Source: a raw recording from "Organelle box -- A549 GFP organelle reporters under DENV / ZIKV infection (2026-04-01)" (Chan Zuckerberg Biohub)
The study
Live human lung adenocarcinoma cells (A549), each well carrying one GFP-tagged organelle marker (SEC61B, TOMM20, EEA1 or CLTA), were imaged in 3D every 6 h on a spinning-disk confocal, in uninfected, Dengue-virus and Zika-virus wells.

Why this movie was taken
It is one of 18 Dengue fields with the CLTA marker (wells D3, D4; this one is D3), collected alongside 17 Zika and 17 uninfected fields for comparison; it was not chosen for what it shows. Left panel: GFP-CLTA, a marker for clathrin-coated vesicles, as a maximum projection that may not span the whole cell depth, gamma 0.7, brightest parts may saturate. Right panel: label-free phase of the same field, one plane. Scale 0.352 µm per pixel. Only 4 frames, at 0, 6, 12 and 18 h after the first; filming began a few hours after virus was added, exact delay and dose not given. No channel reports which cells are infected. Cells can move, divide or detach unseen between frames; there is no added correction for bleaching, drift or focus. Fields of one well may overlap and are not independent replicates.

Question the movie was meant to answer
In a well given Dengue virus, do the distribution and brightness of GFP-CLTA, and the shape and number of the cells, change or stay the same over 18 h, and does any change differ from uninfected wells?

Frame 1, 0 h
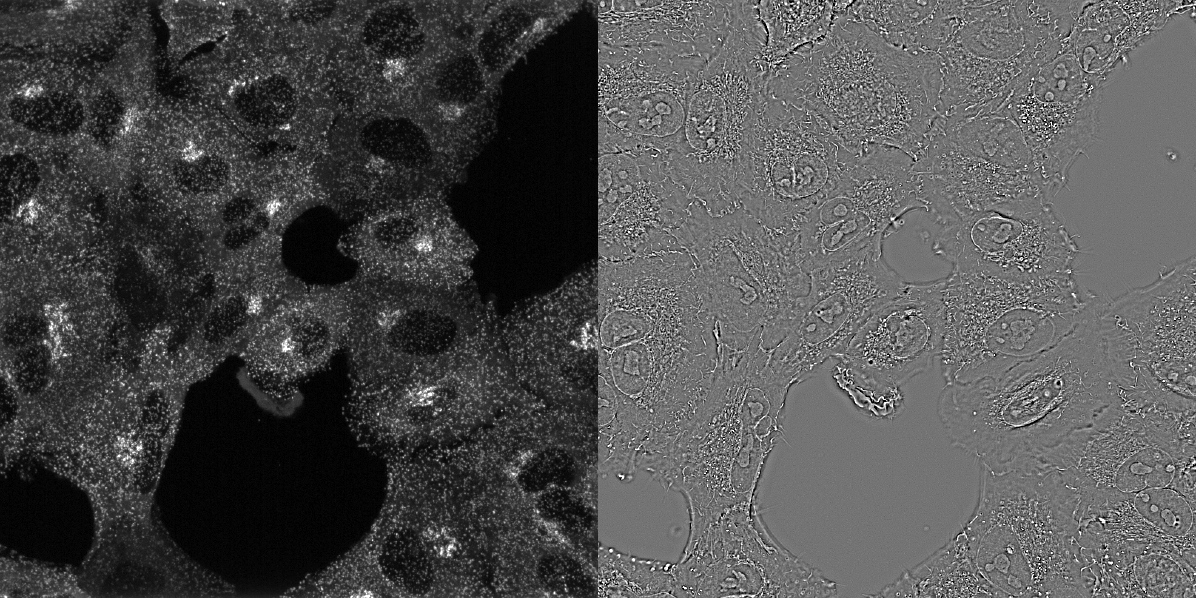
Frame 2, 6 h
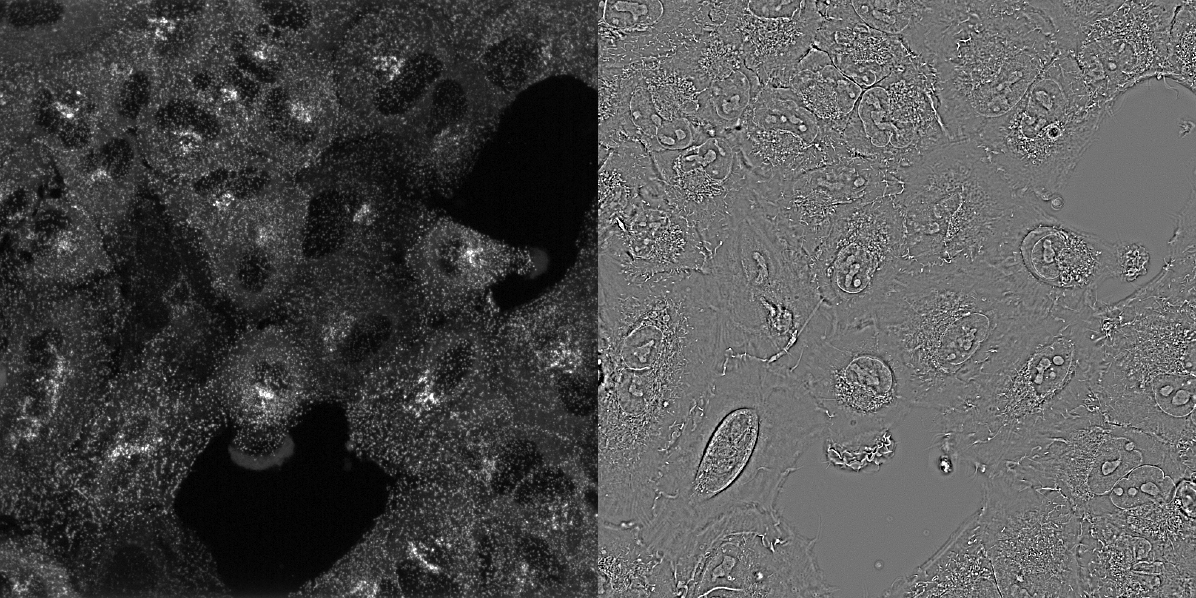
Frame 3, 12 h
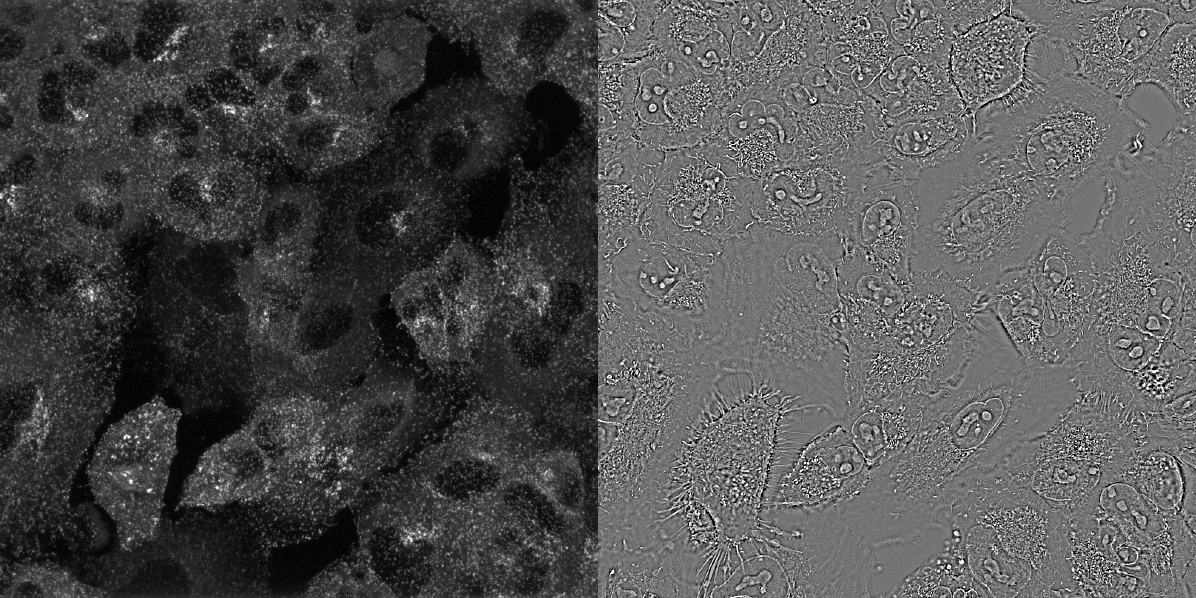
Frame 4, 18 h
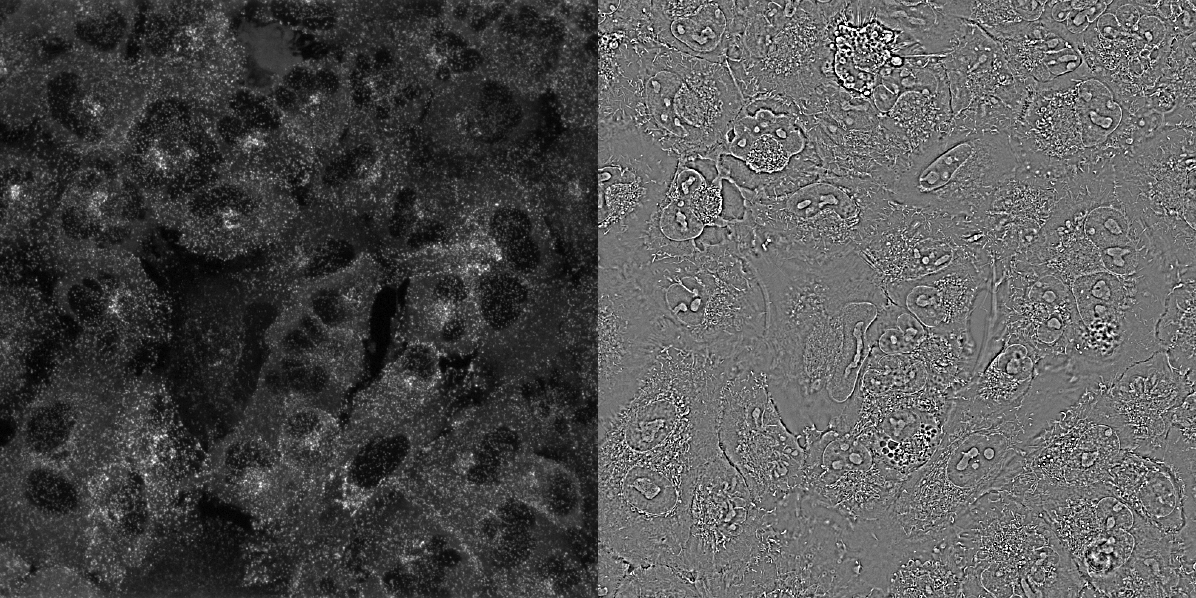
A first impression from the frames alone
One nuclear region may have become several rounded clathrin-free compartments. Seen: at 6 h the compact cell by the gap has one main dark nuclear region with a bright clathrin cluster beside it. At 12 h a bright compact cell in about the same place holds several small rounded areas without GFP-CLTA, with dots between them and no single oval nucleus. At 18 h a cell or tight group beside the slit again holds several dark patches. Known: mitotic errors, failed cytokinesis or slippage can give multinucleate or micronucleated cells, and clathrin supports the mitotic spindle. Inference: this could be an abnormal mitotic exit in the unseen 6 h, but large vacuoles, a deeply lobed nucleus or overlapping cells would also exclude the label. Identity between frames is not secured, and a Dengue cause is not shown.

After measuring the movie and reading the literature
Clathrin-free patches are probably lobed or crowded nuclei
Several dark patches that looked like one cell's nucleus breaking up are probably the lobed or hourglass-shaped nuclei of neighbouring cells pressed together, but the missing DNA and membrane signals mean that one cell with several nuclei cannot be ruled out.

The tests that would decide this case cannot be run: these movies carry no DNA or membrane signal, no z-stack, and only one frame per 6 h. What follows concerns one event in one movie.

The dark areas are real. At 6 h a compact cell has one round nucleus and a clathrin cluster beside it. At 12 h a bright group in about the same place has several GFP-poor areas, and at 18 h so does a row of nuclei beside the slit. The phase image places outlines with nucleolus-like bodies over them, which favours nuclei over vacuoles.

I read the 12 h group as probably two cells, the left with a lobed nucleus and the right with an hourglass one, because there are two granular organelle zones and two clathrin-bright regions. A clathrin-GFP ridge between them looked like a border, but its control weakens it. Relative to local brightness the ridge is 1.38-1.60, yet the same measure along the supposed single hourglass gives 1.59. The ridge cannot separate cells there, and the hourglass could be two nuclei. At 18 h the upper/middle border (1.14-1.15) lies in the range of 3 clearly separate pairs (0.96-1.26) and above 6 of 7 same-cell pairs; one uninfected same-cell pair reaches 1.25. The middle/lower border is less certain.

Lineage is not secured. Outlined nuclear area is 2.35 times that at 6 h, which suits two cells better than one fragmented nucleus, but outlines are coarse. Maximum projection and single-plane phase could have added or split some apparent compartments.

Comparable nuclei occur without this event: 2 distinct cells in 2 uninfected movies, and a pair in the main field at 0 h. A Dengue D4 cell has about four outlined nuclei already at 0 h. Shuffled tiles were positive in 8/12 Dengue, 3/8 uninfected and 2/4 Zika. This leans towards Dengue, but tiles are selected, few, repeated and partly recognisable, and phase focus differs, so no rate difference is shown or excluded. A change from one nucleus to several was followed in none of the five other movies.

The record reports nothing on this. The nearest opened paper found centriolar and spindle defects in Dengue-infected HeLa; another found fewer mitotic, cytokinesis and lamina proteins in Dengue-infected A549. Abnormal mitotic exit is thus plausible but not supported here, and nothing new is established. The archive's nucleus and membrane predictions and z-stacks, with blind scoring of all 52 fields, would be the next test.

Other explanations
1. Ordinary division of the 6 h cell into the 12 h pair (about 25%; compatible with the best explanation). For: similar mean GFP (0.161 against 0.158 and 0.154), similar place. Against: nuclear area per cell not reduced (122 and 160 against 120 um2); summed GFP up 1.38 times; untracked.
2. One multinucleate cell at 12 h (about 20%), or in the middle and lower part at 18 h (about 25%). For: ridge test does not exclude it; such cells exist in the dataset. Against: two organelle zones at 12 h, sharp upper/middle border at 18 h. Where seen with clear phase outlines, D4, multiple nuclei were present from 0 h.
3. Abnormal mitotic exit in the unseen 6 h (about 10%). For: hourglass form is what incomplete separation could leave; total area does not formally exclude it. Against: no mitotic figure, identity untracked, similar nuclei in uninfected wells.
4. Nucleus squeezed by crowding or migration (about 30% as cause of the hourglass). For: detected cell cover rises from 0.79 to 0.99. Untested.
5. DNA-free vacuoles (about 4%). Against: nucleolus-like bodies inside. No DNA signal to settle it.
6. Dengue-caused nuclear change (about 5%). For: 8/12 against 3/8 positive tiles. Against: not distinguishable at this size (Fisher two-sided about 0.36 by hand, treating non-independent tiles as independent); infection status unknown.
7. Projection artefact. The GFP panel is a maximum projection: dots above or below can cover a nucleus and split it into false compartments, and overlapped cells can merge. Phase is one plane and can cut one folded nucleus into several outlines. This could have produced part of the apparent compartment number, though not the phase outlines as such.

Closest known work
Nearest opened paper: PMC5303270 (passages): Zika, and Dengue-2 in HeLa, give extra foci of centriolar proteins and spindle positioning defects. Same: Dengue and cell division. Differs: immunofluorescence, HeLa, no interphase nuclear counts in the passages read. What this movie adds as new: nothing established.
- PMC5180086 (passages): Zika raises abnormal mitoses and micronuclei in live neural progenitors, 24-72 h, 10 min frames. Differs: virus, cells, DNA label.
- PMC3966871 (passages): Dengue-2-infected A549 have less AURKB, PLK1, anillin, RACGAP1, ECT2 and lamin B1. Same virus and line; nuclear number or shape not found in passages read.
- PMC4891019 (passages): live cytokinesis regression to binucleate and multinucleate cells after chrysotile. Same proposed outcome, different cause and cells.
- PMC10464468 (passages): silica-induced cytokinesis failure and multinucleation in liver cells.
- PMC2994903 (abstract only): CLTA binds MAD2B and both lie on the spindle.
- PMC5371643 (abstract only): review of non-round nuclei.
No opened paper gave a baseline rate of lobed or multinucleate cells in untreated A549.

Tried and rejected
- GFP ridge as a cell border: control run after the first draft. It supports the 18 h upper/middle border but fails at 12 h, where the hourglass itself gives 1.59; confidence lowered from 80% to 65%. Lines were placed by hand, few pairs.
- Automatic counts of GFP-dark areas: also picks up gaps and texture and splits nuclei; fraction under 45 um2 was 0.53-0.77 across conditions. Not usable.
- Shuffled tiles: one reader, scored before the key was printed, detector-selected, two tiles recognisable, both uninfected D2 positives at the same place. The direction (8/12 Dengue, 3/8 uninfected) goes against a 'no difference' claim, so none is made.
- Registration: inconsistent.
- Several uninfected close-ups were out of phase focus, so lobed nuclei there may be under-counted.
- Summed GFP and nuclear area: coarse, supportive only.

